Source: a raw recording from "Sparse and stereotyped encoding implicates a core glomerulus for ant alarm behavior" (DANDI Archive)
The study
The authors image odour-evoked calcium in the antennal lobe, the brain's first smell centre, of living clonal raider ants (Ooceraea biroi), and ask how alarm pheromones are represented across glomeruli and how alike this is between individuals.

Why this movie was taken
It is one of many recordings, each of one odour in one ant: alarm pheromones, general odorants or paraffin oil as control. This one belongs to the general odorant set: 48% propionic acid, given from 2.3 to 7.3 s, to a 60-day-old worker. GCaMP6s is expressed in olfactory sensory neurons (ObirOrco-QF2, 15xQUAS-GCaMP6s); their axons end in glomeruli, which brighten as calcium rises. Right antennal lobe; lateral up, anterior right, though the picture may be rotated or mirrored. Left panel: fluorescence, dim planes brightened. Right panel: rise over the first two volumes, black 0% or less to white +367%; falls are not shown, and movement or depth drift can cause speckle, patches or bright edges. Both are maximum projections of 8 of 33 planes (35-140 µm deep, 15 µm apart), so depths overlap and some tissue is missed. Sideways movement was corrected; bleaching was not. 40 volumes, about 1.2 s apart, 0 to 47.18 s; 0.385 µm per pixel. It was not chosen for what it shows.

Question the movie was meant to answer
Does fluorescence in the antennal lobe change around the propionic acid stimulus, and if so where, when and for how long?

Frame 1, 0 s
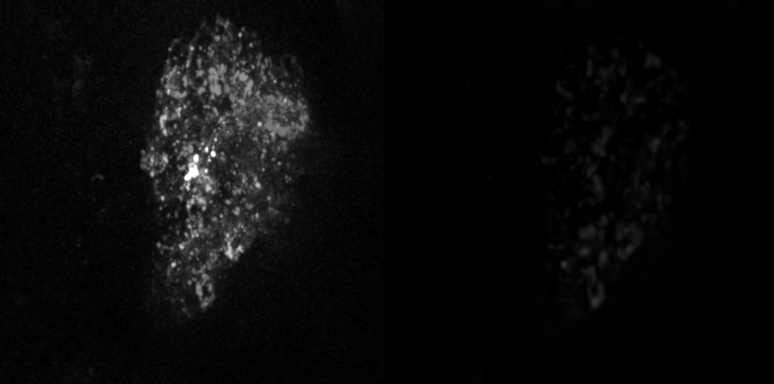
The antennal lobe is the ant brain's first smell centre, and the GCaMP6s here reports calcium in the sensory side of it. Olfactory sensory neurons that express the co-receptor Orco run their axons from the antenna into the lobe and end in glomeruli; in insects generally, neurons sharing a receptor converge on the same glomerulus. Clonal raider ants have about 500 glomeruli (PMC11265976), which fits the dense mosaic of small clumps and rings seen here. When an odour opens the Orco-containing channels, the neurons fire, calcium enters their terminals, and the matching glomeruli should brighten.

Propionic acid is an interesting test. In flies, small acids are detected largely by ionotropic receptors, and such neurons would be unlabelled here unless they also express Orco; in flies many neurons do express both co-receptor families (PMC9020824). A later study of this same transgenic line did record propionic acid responses in some glomeruli, plus very small falls in two others (PMC11265976). A sparse rise is therefore a fair expectation, and a fall would not be shown.

The odour is still 2.3 s away, so the lobe is at rest. Its outline and many glomeruli are visible through baseline GCaMP6s, whose brightness mixes expression level with resting calcium. An intensely bright clump near the middle continues into a few beads and a faint fibre running toward the anterior-lateral lobe, so it may be an axon bundle or strongly expressing terminals. The rise map shows only faint patches, as expected because this volume is part of its own baseline.

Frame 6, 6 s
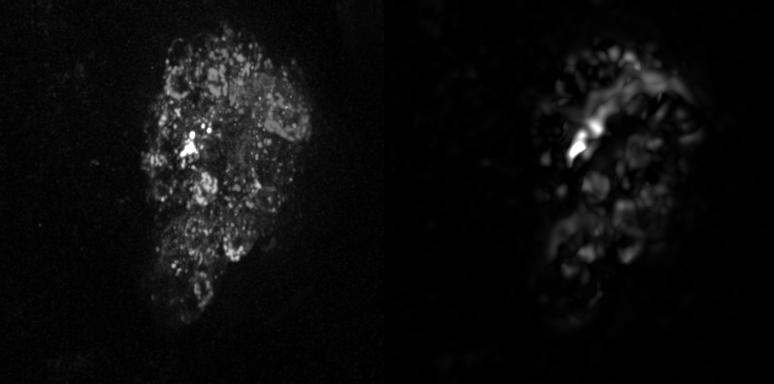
About 3.7 s into the odour, the lobe gives no clear sign of a broad sensory response, and displaced tissue accounts for much of the apparent rise. Between 5 and 6 s the bright clump jumps about 9 µm laterally and the beads beside it jump with it, while ringed glomeruli at the posterior-lateral edge and the medial end stay within about 1 µm. Stretching tissue would move in a graded way, so a single imaged plane has probably been realigned or cut at a new depth, and no lobe-wide deformation need be invoked. The strongest streak in the rise map lies where the clump has moved to, and is therefore displacement. The curved band across the lateral half appears within about 0.1 s of odour onset, breaks up at 4 s and returns at 5 s, an on-off pattern that also suits displacement better than slowly decaying GCaMP6s.

One better candidate is a rounded glomerulus just medial to the clump, whose rise grows from about 40% at 4 s to 70% at 6 s. Its olfactory sensory neurons may be firing and loading their terminals with calcium. However, similar tissue was visible there at 1 s, when the lobe was cut at a visibly different depth, so a depth shift could also explain it.

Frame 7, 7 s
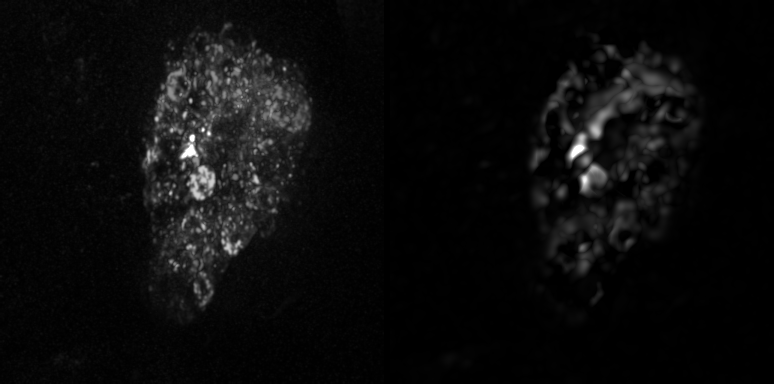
The glomerulus just medial to the bright clump strengthens as the odour ends, making it the best candidate for a propionic acid response. Its granular terminals are brighter and more complete than a second earlier, and its rise has about doubled since 6 s. If this is calcium, sensory neurons converging there are still firing, or GCaMP6s is still integrating their late spikes, since its signal builds and decays over about a second or more.

Depth drift is a serious rival, because the lobe changes more in this second than at any earlier time during the odour. The large anterior-lateral glomerulus loses its crisp outline, and the picture as a whole now matches the first volume poorly, so the planes cut different tissue. The candidate has also shifted slightly laterally, and its strongest rise lies along its edges, especially posteriorly, as displacement would give.

The curved lateral band now lasts from 5 to 7 s, so my on-off argument against it is weaker, although it still ignores glomerular boundaries. Persistence alone will not settle the matter: in another ant given the same acid, one glomerulus began to brighten at about 7 s and took over half a minute to fade. A smooth fade while the surrounding tissue holds still would favour calcium; changes locked to tissue position would favour drift.

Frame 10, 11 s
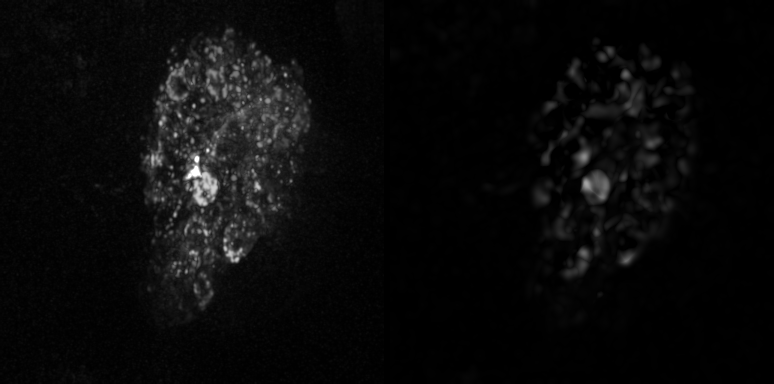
The glomerulus just medial to the bright clump stays brighter than before the odour while the tissue beside it jumps back, so its signal does not depend on that jump. Between 10 and 11 s the clump and its beads return about 9 µm medially to their starting place, almost against this glomerulus, and the strong streak and curved lateral band collapse together. Calcium bound to GCaMP6s would rarely clear from so much tissue in one volume, so the band was mostly displacement.

The glomerulus behaves differently. Its apparent rise is about 160% at 8 s, drops to about 100% at 10 s as the bright edge crescents disappear, and is about 115% at 11 s, now filling most of its rounded outline. Its granular terminals themselves do not fade over these volumes; they become slightly brighter. There is therefore no clear peak at odour offset followed by decay. Sensory neurons that are still firing could hold calcium up, but the large anterior-lateral glomerulus remains blurred, so the sampled depth is still different from the start and could explain the same brightening.

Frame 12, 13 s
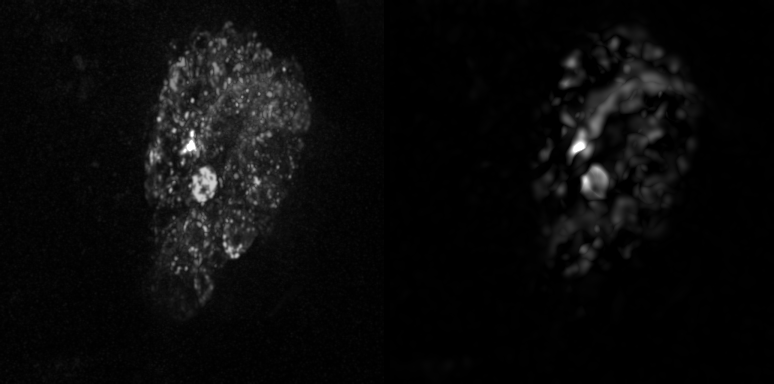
The candidate glomerulus goes on brightening about 5 to 6 s after the odour ended, so its signal is not declining from a peak at odour offset. Its granular terminals stay bright and barely shift, and its rise climbs to about 150% by 13 s, most intense along the posterior edge. Lingering acid could keep its sensory neurons firing, and calcium that outlasts the stimulus would be normal, but a slow change of depth would give the same climb.

Between 11 and 12 s the bright clump jumps laterally to the position it held during the odour, and stays there at 13 s. The streak and curved lateral band reappear with the jump, without a new odour pulse, which strongly supports displacement and shows that this shift is not tied to the stimulus. The ringed glomerulus at the posterior-lateral edge also loses its outline, and the match to the first volume worsens, so the depth sampled has probably changed further. Some calcium response remains plausible, though its size and duration cannot yet be read from this signal.

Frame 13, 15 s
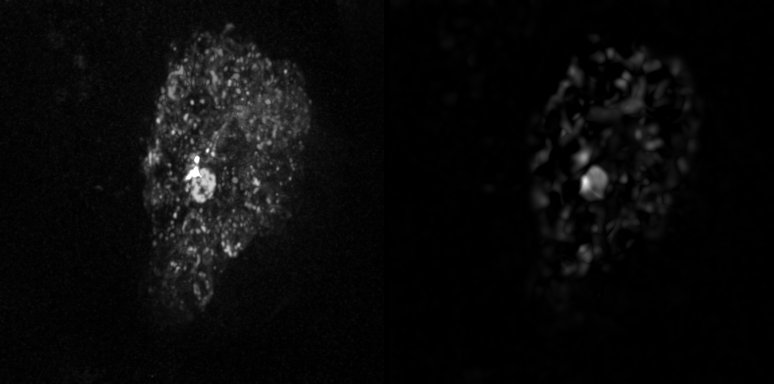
The candidate glomerulus stays bright while the bright clump jumps back beside it, so its rise does not come from that sideways shift. Between 13 and 15 s the clump returns medially to touch this glomerulus, the strong streak largely disappears and the curved lateral band breaks into fragments. The posterior-lateral ring and a large ring in the medial lobe both change outline, and the whole picture still matches the start poorly, so the sampled depth remains different.

The glomerulus keeps a rise near 145% across its rounded profile in both clump positions. Its sensory terminals may still hold raised calcium about 7 s after the odour ended. In other ants of this set, glomeruli given propionic acid or an alarm pheromone stayed bright for well over 10 s, so that duration would not be unusual for prolonged firing or lingering odour. A slow, lasting depth offset remains the main rival, and the adjacent clump may add brightness along the posterior edge.

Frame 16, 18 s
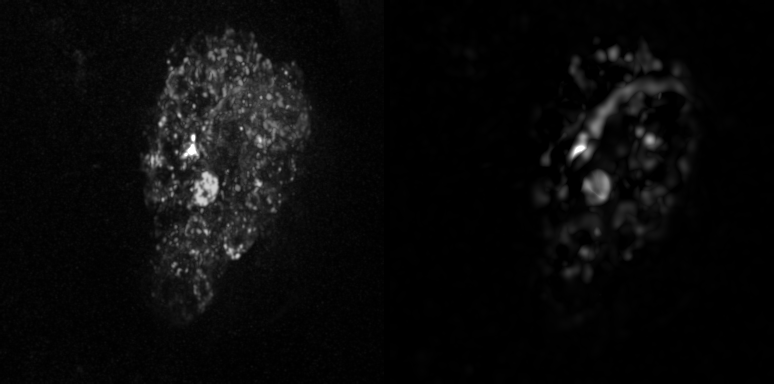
The candidate glomerulus keeps most of its raised signal while the tissue around the clump flips back and forth from one volume to the next. The bright clump lies laterally at 16 s, touches the glomerulus at 17 s and is lateral again at 18 s; the curved band appears, breaks up and reappears with it. Each jump covers about 9 µm between nearly the same two positions, while glomeruli elsewhere stay within a micrometre or so. Muscle or haemolymph movement would give graded shifts shared by neighbouring tissue, so these flips more likely reflect how one plane was aligned or cut, and they carry no physiological rhythm.

The glomerulus's posterior hot edge stays strong at 16 s with the clump away, then weakens at 17 s with it touching, so I was probably wrong to blame the clump. Fading there may mean calcium is beginning to clear, but slow depth drift could do the same.

A small rounded spot in the anterior lobe brightens at 17 s and persists at 18 s. Its sensory terminals may have gained calcium, but appearing almost 10 s after the odour, it is more likely drift or spontaneous firing than a direct response.

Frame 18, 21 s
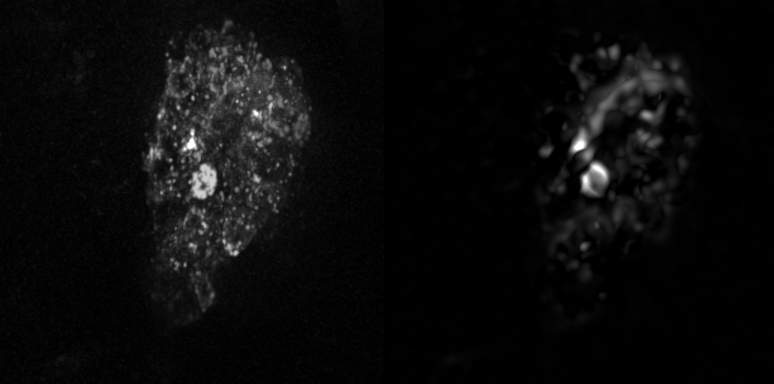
The lobe slides into a new position and probably a new depth, and the candidate glomerulus brightens abruptly more than 13 s after the odour ended. From 18 to 19 s its rise slips from about 130% to 105%, as the lobe comes a little closer to its starting appearance; by 21 s, as that match is lost again, the rise nearly doubles to about 190%. The glomerulus has shifted laterally, its granular terminals look brighter and more complete, and the rise is much stronger along the lateral and posterior edges than in the centre. That bright rim is what displacement would give, while the fuller granules suit a plane cutting through more of its terminals. The neighbouring clump dims as its own shape changes, which also points to depth.

Renewed firing of its sensory neurons, spontaneous or from lingering acid, could add calcium, but cannot be separated from motion here. The fading I read at 17 s as possible calcium clearance is therefore weaker evidence than I suggested. The small anterior spot is replaced by patches lying more laterally, which favours drift over activity there too.

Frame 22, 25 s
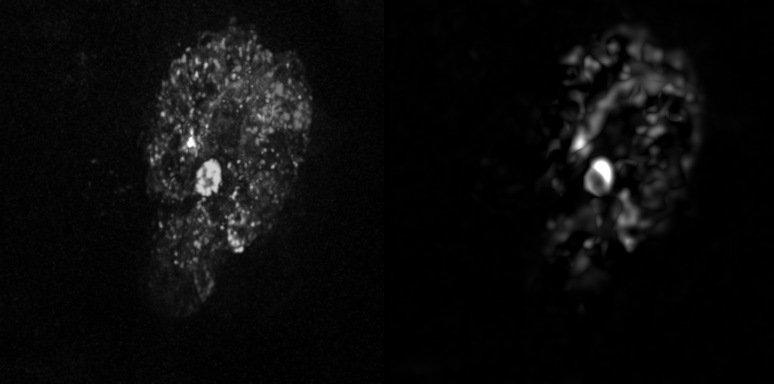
The lobe holds nearly still until 24 s, then shifts again within one volume, and the candidate glomerulus moves with it. From 22 to 24 s its rise keeps nearly the same strength, close to 190%, and the same bright lateral and posterior rims. A plateau this long after the odour could be prolonged firing, since in another ant given propionic acid a glomerulus also held its rise until about this time, but the rims mark displacement and a lasting offset in depth would give a plateau as well.

At 25 s the glomerulus slides anterior and lateral, its brightest rise jumps from the posterior edge to the anterior-lateral edge, and the signal reaches its highest level, about 230%. A rim that switches to the leading side is displacement. Its granules also look fuller while the neighbouring clump shrinks and a patch at the medial-anterior margin brightens, and the lobe now resembles its first volume least of all. The largest signal thus coincides with the largest change of depth, 18 s after the odour stopped.

At 15 s I left prolonged calcium and depth offset open; slow drift now explains much of this late signal, though an earlier response during or soon after the odour remains possible.

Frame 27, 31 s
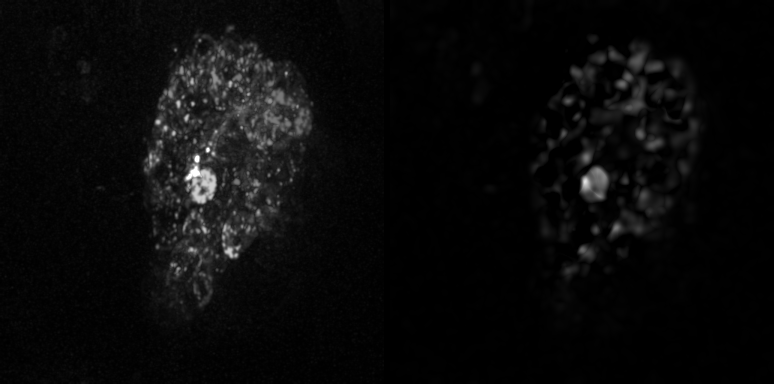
The tissue returns part of the way toward its early appearance in two steps, and the candidate glomerulus keeps a raised signal about 24 s after the odour ended. It stays displaced until 27 s, shifts partly back by 28 s, holds to 30 s, then returns within one volume at 31 s. The bright clump again touches the glomerulus, the curved lateral band breaks up, and the large anterior-lateral glomerulus regains some outline, so sampling is probably closer to its early depth.

The glomerulus's rise falls with these steps, from about 220% at 27 s to about 145% at 31 s. Its intense anterior-lateral rim weakens with the first step and is gone after the second, confirming it as displacement. What remains is a more moderate, fairly even rise across its profile, with a brighter posterior edge. Sideways displacement alone would not brighten the whole profile, so my 25 s emphasis on rims missed this component. Its sensory terminals may still hold raised calcium, which after so long would need sustained firing in addition to slow GCaMP6s decay. A residual depth offset is at least as likely, because the decline comes in steps with the tissue and not as a smooth fade.

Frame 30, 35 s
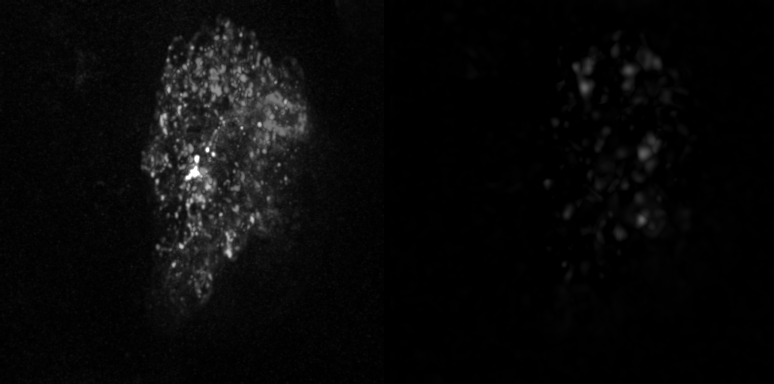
The candidate glomerulus loses its whole signal within one volume, showing that its long-lasting rise was mostly a change in sampled depth rather than calcium. From 31 to 34 s its posterior hot edge fades, but its granular terminals and even rise persist. At 35 s those terminals are replaced by finer puncta and the rise is gone, while the adjacent bright clump barely moves. GCaMP6s should need more than one volume to release calcium and dim this completely, even if firing stopped at once. Much of the scattered rise elsewhere collapses too, so the lobe has probably returned close to its baseline depth.

With planes 15 µm apart and a glomerulus of roughly that size, a few micrometres of drift could bring its bright terminals into or out of a plane. The sustained firing I offered at 31 s is therefore unlikely, and even the early response near odour offset is now doubtful. Paired spots in the anterior lobe remain raised, but appeared far too late to be tied to the acid.

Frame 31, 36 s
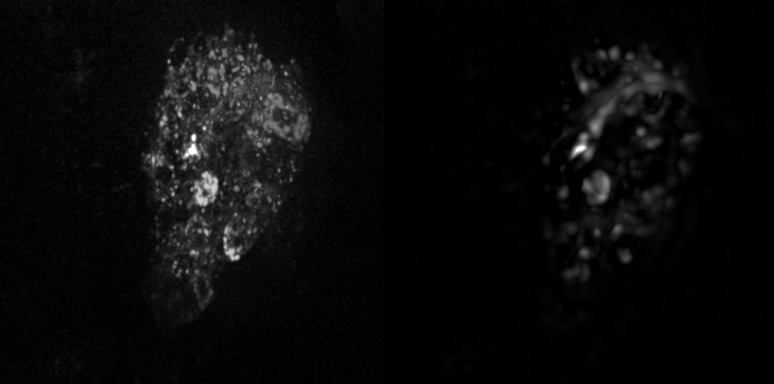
The candidate glomerulus reappears complete within one volume, almost 29 s after the odour ended, as the sampled tissue changes again. The fine puncta seen there at 35 s give way to a ring of coarse, bright terminals, and the rise again fills most of its profile, at about 105%. A sudden burst of firing could raise calcium this fast, but disappearing and returning over successive volumes, the second time with a large tissue shift, strongly supports terminals moving out of and into a sampled plane.

The rest of the lobe agrees. The bright clump jumps about 9 µm laterally, while glomeruli in the posterior, anterior and medial lobe stay within about 1 µm sideways, so one plane has shifted alone and the lobe is not stretching. The strong streak and curved band return with that plane. Both the large anterior-lateral glomerulus and a ring at the medial-anterior margin sharpen, which sideways movement would not do. The return toward baseline depth I inferred at 35 s was therefore only brief. The paired anterior spots shrink and shift, so they too were probably drift.

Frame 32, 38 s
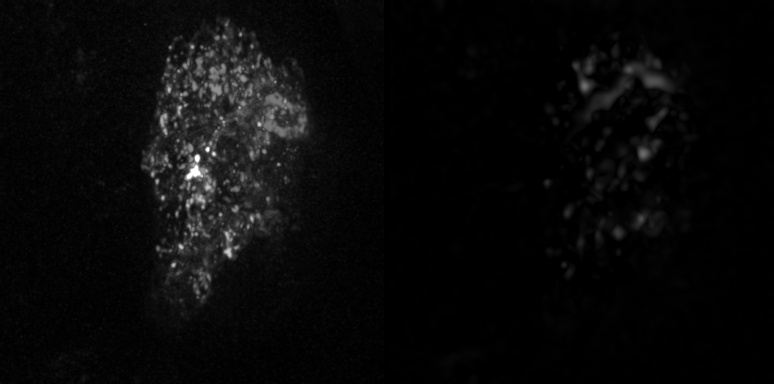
The candidate glomerulus vanishes a second time within one volume, so its signal is following the sampled tissue and not the acid. Its ring of coarse terminals gives way to fine puncta and its rise falls from over 100% to near zero, faster and more completely than GCaMP6s should decay after firing stops. The lobe as a whole again closely resembles its first volume, as it did at 35 s, which points to a return near baseline depth. The ring at the medial-anterior margin loses its outline, leaving a compact bright spot.

The bright clump returns about 9 µm medially, the strong streak disappears, and the curved band weakens and fragments. This sideways jump is not what hides the glomerulus, because earlier returns of the clump, such as at 15 and 31 s, left it bright; depth alone can place its terminals just outside the sampled planes. An anterior spot brightens again, but about 30 s after the odour, so drift or spontaneous firing is more likely than a response.

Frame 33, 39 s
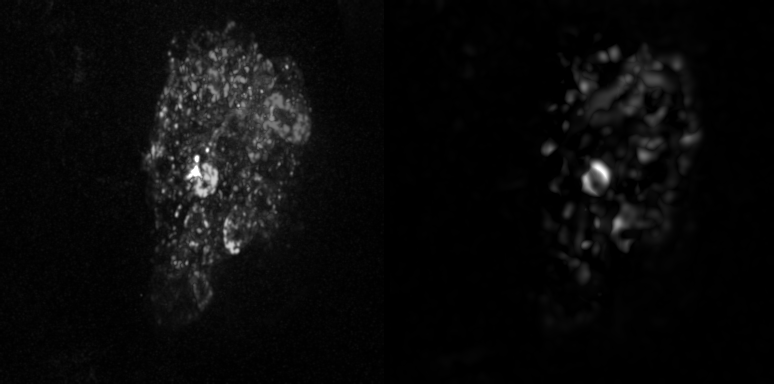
The candidate glomerulus reappears within one volume, over 31 s after the acid ended, and this time a depth change alone seems to bring it back. The bright clump stays in its medial position beside it and changes only in shape, so the sideways jump that accompanied the 36 s return is absent. Its fine puncta give way to a coarse ring of sensory terminals, with the strongest rise in crescents along its anterior-lateral and posterior-medial edges.

Other glomeruli change with it: the ring at the medial-anterior margin opens out from a compact bright spot, the ringed glomerulus at the medial end becomes better outlined, and the large anterior-lateral glomerulus regains its contour. A shared calcium burst could brighten several of these, but would not redraw their cross-sections together. The match to the first volume is lost in the same step. Depth is thus evidently independent of the clump's position, as the 38 s change suggested. Nothing here can be assigned to propionic acid.

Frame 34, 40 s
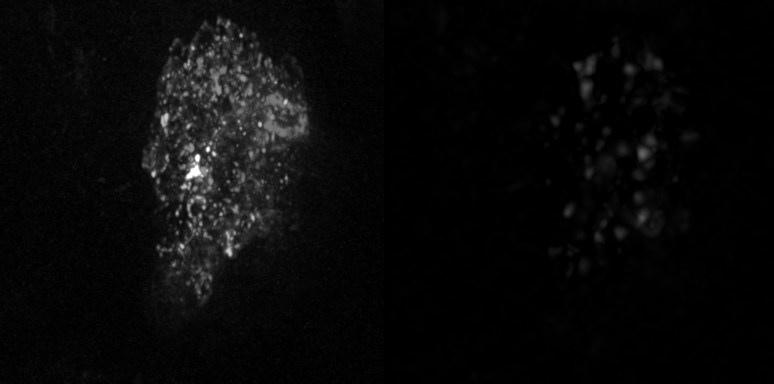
The candidate glomerulus vanishes a third time, and the whole lobe swings back toward its baseline depth with it. Its coarse ring of sensory terminals becomes scattered fine puncta within one volume, while the bright clump beside it barely moves, so this is again mainly a depth change. The ring at the medial-anterior margin shrinks to a compact spot and the one at the medial end breaks into puncta. Yet the large anterior-lateral glomerulus fills out into a broader ring and a small ring medial to the candidate sharpens, which argues against a general fall in calcium or bleaching.

The curved lateral band and most of the scattered rise disappear together, leaving only dim, isolated patches. In this near-baseline position, as at 35 s, no glomerulus shows a strong rise, so there is no sign of lasting calcium from the acid. That cannot exclude a brief response during the odour, when the tissue was displaced.

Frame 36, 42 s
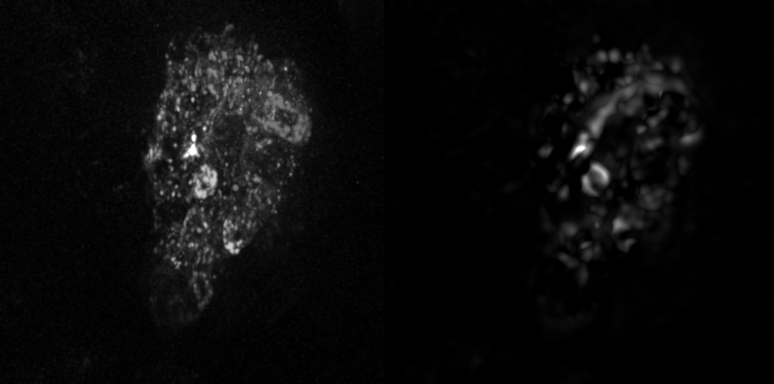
The sampled tissue changes in two separable steps, and the candidate glomerulus returns with the first, about 34 s after the acid ended. At 41 s its coarse ring of sensory terminals reappears beside the still-medial bright clump, while the ring at the medial-anterior margin opens out again, so the planes have probably moved back into both. At 42 s the clump jumps about 9 µm laterally, and only then do the intense streak and full curved band appear. Posterior and medial glomeruli move laterally too, but by only 2 to 3 µm, so a small real shift of the tissue may accompany the larger jump of the clump's plane.

The glomerulus's rise follows the same order: it fills most of the profile at 41 s, then becomes two crescents around a dimmer centre once the tissue shifts sideways. At 11 s an even fill could still be read as calcium, but depth change can evidently produce it too, so the fill is no evidence either way. Spontaneous firing could add some signal, but nothing here requires it or points to propionic acid.

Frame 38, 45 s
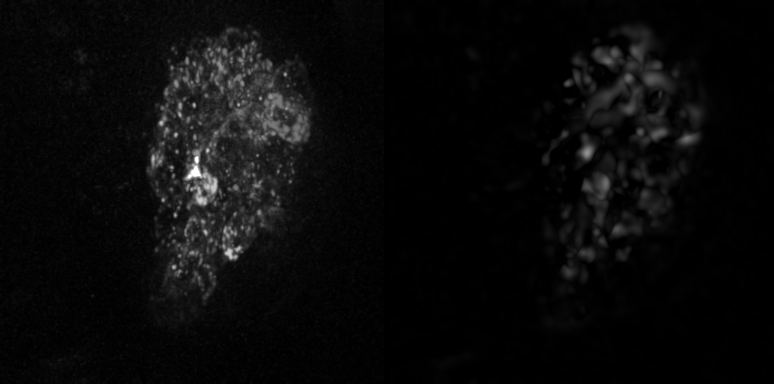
The candidate glomerulus fades over two volumes, more than 37 s after the acid ended, while the bright clump returns beside it in one. By 44 s the clump has jumped back medially against the glomerulus and the intense streak has gone. The glomerulus's crescents merge into a weaker, more even fill, as expected when sideways displacement is removed but a depth offset remains.

By 45 s the clump partly covers it, its coarse ring of sensory terminals is incomplete and its rise is patchy, down to about 75% from about 115% at 42 s. Falling calcium could dim it gradually, but the ring at the medial-anterior margin also loses definition while a diffuse patch appears beside it, so the sampled planes are probably only partway out of its terminals. The curved band breaks into pieces and new patches replace it, more like a change of cut than a response.

The thin, beaded fibre seen near the clump since the first volumes again runs toward the anterior-lateral lobe. It is probably an axon bundle, which makes debris a less likely identity for the clump.

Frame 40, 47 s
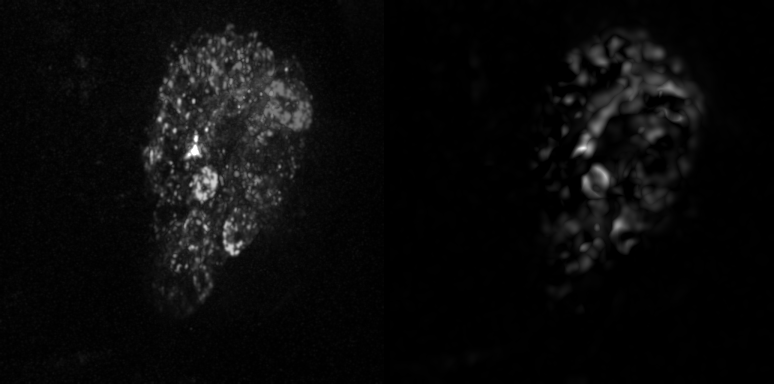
The candidate glomerulus brightens once more as the recording ends, almost 39 s after the acid stopped, so the fading I read at 45 s was only a brief excursion. At 46 s the bright clump still lies medially against it and the curved band has nearly gone, yet the glomerulus gains an intense anterior-lateral rim around a dim centre, which suits a small shift of its terminals. At 47 s the clump jumps laterally to its usual second position, the streak and full curved band return, and the glomerulus stands clear as a complete coarse ring. The ring at the medial-anterior margin opens out too, again pointing to depth.

Over the whole movie, no lasting calcium rise can be assigned to propionic acid. The signal in this glomerulus began during the odour and could include real sensory firing, but it was largest at 25 s, when the lobe least resembled its first volume, and was lost each time the lobe came back close to that state. Other ants of this line do respond to propionic acid in some glomeruli (PMC11265976), so movement or missed depths may be hiding a response here; weak sensitivity in this ant is only a possibility.

